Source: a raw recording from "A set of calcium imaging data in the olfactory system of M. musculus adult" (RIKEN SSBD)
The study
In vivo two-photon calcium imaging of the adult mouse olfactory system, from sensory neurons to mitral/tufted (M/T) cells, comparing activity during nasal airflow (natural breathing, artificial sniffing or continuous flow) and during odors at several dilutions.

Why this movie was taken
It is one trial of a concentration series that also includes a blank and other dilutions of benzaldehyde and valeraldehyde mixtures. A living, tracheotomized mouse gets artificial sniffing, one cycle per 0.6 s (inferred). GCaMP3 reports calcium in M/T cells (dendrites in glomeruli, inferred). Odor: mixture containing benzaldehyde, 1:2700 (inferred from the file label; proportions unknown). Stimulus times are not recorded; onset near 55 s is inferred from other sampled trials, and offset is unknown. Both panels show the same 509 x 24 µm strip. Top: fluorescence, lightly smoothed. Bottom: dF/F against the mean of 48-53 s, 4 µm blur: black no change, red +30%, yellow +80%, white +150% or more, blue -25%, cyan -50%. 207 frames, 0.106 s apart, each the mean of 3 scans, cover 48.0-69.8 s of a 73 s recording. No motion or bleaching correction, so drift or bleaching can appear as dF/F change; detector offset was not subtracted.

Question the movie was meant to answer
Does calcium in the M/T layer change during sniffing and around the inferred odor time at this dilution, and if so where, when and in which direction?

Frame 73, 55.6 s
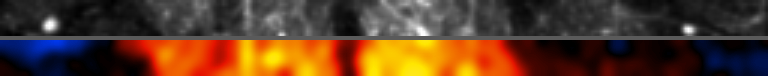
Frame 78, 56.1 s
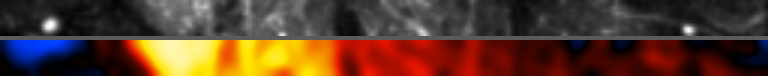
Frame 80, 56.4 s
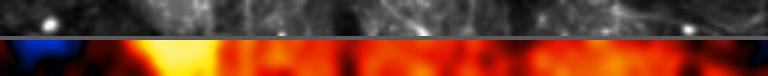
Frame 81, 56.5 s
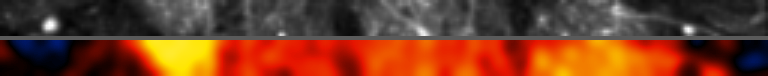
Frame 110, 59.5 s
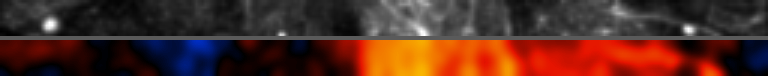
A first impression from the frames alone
Odor moves two glomeruli about half a sniff away from the central tuft. Notes measured the third patch cycling in step with the central tuft before odor, then peaking about 0.25-0.3 s away from it from 56.2 to 61.6 s. The sheets agree: at 59.1 s the pair is raised with the central tuft moderate, at 59.5 s the central tuft is high with the pair at or below mean, and at 59.7 s the neighbour is raised again. Opposite changes in stationary tissue are hard to attribute to movement. Inference: airflow-driven and odor-driven inputs may arrive at different sniff phases, or a strong volley may be followed by inhibition that delays the next peak.

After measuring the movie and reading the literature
Odor splits neighboring glomeruli into opposite sniff phases
In one mouse breathing by machine, odor made two neighboring spots in the smell centre peak earlier in each sniff while the spot beside them peaked later, so that for about five seconds they rose and fell in near-opposition; the cause of the shift was not tested.

What cannot be said comes first: the movies carry no airflow trace, no sensory-input signal and no block of inhibition, and come from one mouse with one trial per condition. The phase shift is seen; its cause is untested.

Before odor, every patch of M/T dendrites pulses once per artificial sniff (0.6 s). The third patch peaks almost with the central tuft (-16 ms); its neighbor already leads by 129 ms, so 'in step' is true for one of the two. From 56.2 to 61.6 s the third patch leads by 245 ms and the neighbor by 292 ms, near-opposition in 9 of 9 cycles. Undetrended frame-to-frame changes turn from positively to negatively correlated (third patch +0.68 to -0.62, neighbor +0.16 to -0.77). Both sides move: against the far-right patch the pair goes earlier and the tuft later.

Display, averaging and excerpting are unlikely to have produced this. Drift is tiny, averaging only weakens the rhythm by 5%, and simulation plus a second fit return the same answer.

Across the four odor trials, the third patch advances and the tuft is delayed in 4 of 4, against 0 of 1 blank. The full claim, both patches of the pair in clean opposition, holds in 1 of 4: the neighbor is silenced or irregular elsewhere. At benzaldehyde 1:100 the third patch opposes the tuft for only three cycles. Also against a simple story, the blank's third patch leads the tuft by 142-187 ms with no odor, so baseline phase is not fixed, and the blank has its own transient in the tuft near 55.6 s.

The favored reading is the first reader's first idea: odor drive reaches the pair early in the sniff. The second, inhibition delaying the pair's own next peak, fits less well because the neighbor's second peak arrives early. Inhibition may help delay the tuft, but ongoing activity of this pair is not required, since the tuft stays late at 1:100 when the pair is nearly flat.

The nearest paper opened, PMC7378796, shows mitral cells advancing in the sniff during excitatory odors. Input latency also depends on glomerulus and odor (PMC8059884). The probable source, Iwata et al. 2017, names phase coding in its title but could not be read. What is left is the simultaneous opposite shift in neighbors and two single-trial leads. The finding is real, but probably what the experiment was designed to show.

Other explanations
1. Inhibition from the active pair delays C. For: C delayed in 4 of 4 odor trials; the far-left patch is pushed down at 55.6-56.5 s. Against: C stays late at 59.2-61.6 s in Bz100 and Val100 when the pair is nearly flat (amplitudes 0.004-0.016). Whole cause 0.15; inhibition from any glomeruli as a part 0.4; untested.
2. A volley followed by inhibition delays the pair's own next peak. For: the pair is later silenced, and phase alone cannot tell an advance from a delay of almost three quarters of a cycle. Against: G4's second peak comes early (0.33 s after the first). G3's first peak is not resolved. Likelihood 0.1.
3. Slow or saturating indicator. Could delay C in part; cannot advance the pair. Whole cause 0.05.
4. Motion, focus, detrending, averaging or shared light. Checks speak against. 0.02.
5. Airflow or valve change at switching. For: the blank also has transients in C (55.6 s) and R (56.4 s), so the main movie's first C peak may not be odor. Against: no significant lasting shift in the blank. 0.05.
6. Wandering baseline phase. For: before odor G3 leads C by 142 ms in the blank but by -5 to 40 ms in the four odor trials; the blank drifts a further 46 ms. Against: odor-trial G3-C shifts are 231-289 ms and start at onset. 0.05.

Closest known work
Nearest opened: PMC7378796 (passages read). In anesthetized mice putative mitral cells advance within the sniff during excitatory odors (268.6 to 206.7 ms after inhalation), more for stronger responses; putative tufted cells do not. Same: odor-evoked phase advance on a sniff-locked baseline. Differs: single-cell electrophysiology, smaller advance. Left over here: simultaneous opposite shifts in neighboring glomeruli.

PMC8059884 (passages read): glutamate input to M/T dendrites has glomerulus- and odorant-specific latency; range 127 ms in awake mice. Differs: glutamate, smaller spread.

PMC6597857 (passages read): artificial inhalation and two-photon imaging; M/T timing is more diverse than sensory input, and suppression occurs. Differs: responses to single inhalations.

PMC3610170 (passages read): two-photon sniff-locked M/T glomerular signals in anesthetized mice; no odor-induced antiphase in the passages read.

Iwata et al. 2017 (no PMC id, not opened): by title the same phenomenon.

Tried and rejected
Motion, bright-spot rhythm, saturation, repeated frames. Detrending bias, by simulation and a second fit in all five movies. Averaging: a three-scan mean reduces the rhythm by about 5% and moves all patches' phase equally; patches in one strip share scan lines, so they have the same timing (inference). The 48-69.8 s excerpt covers onset and the whole antiphase period. Misaligned patches between movies (up to 3 native px): realigned, same result. Dropped: only the pair moves; the neighbor was in step before odor; the whole pair repeats at other doses; odor as sole cause of the first C transient; my earlier statement that the pair's peaks stay one sniff apart through onset (G4's first interval is short).

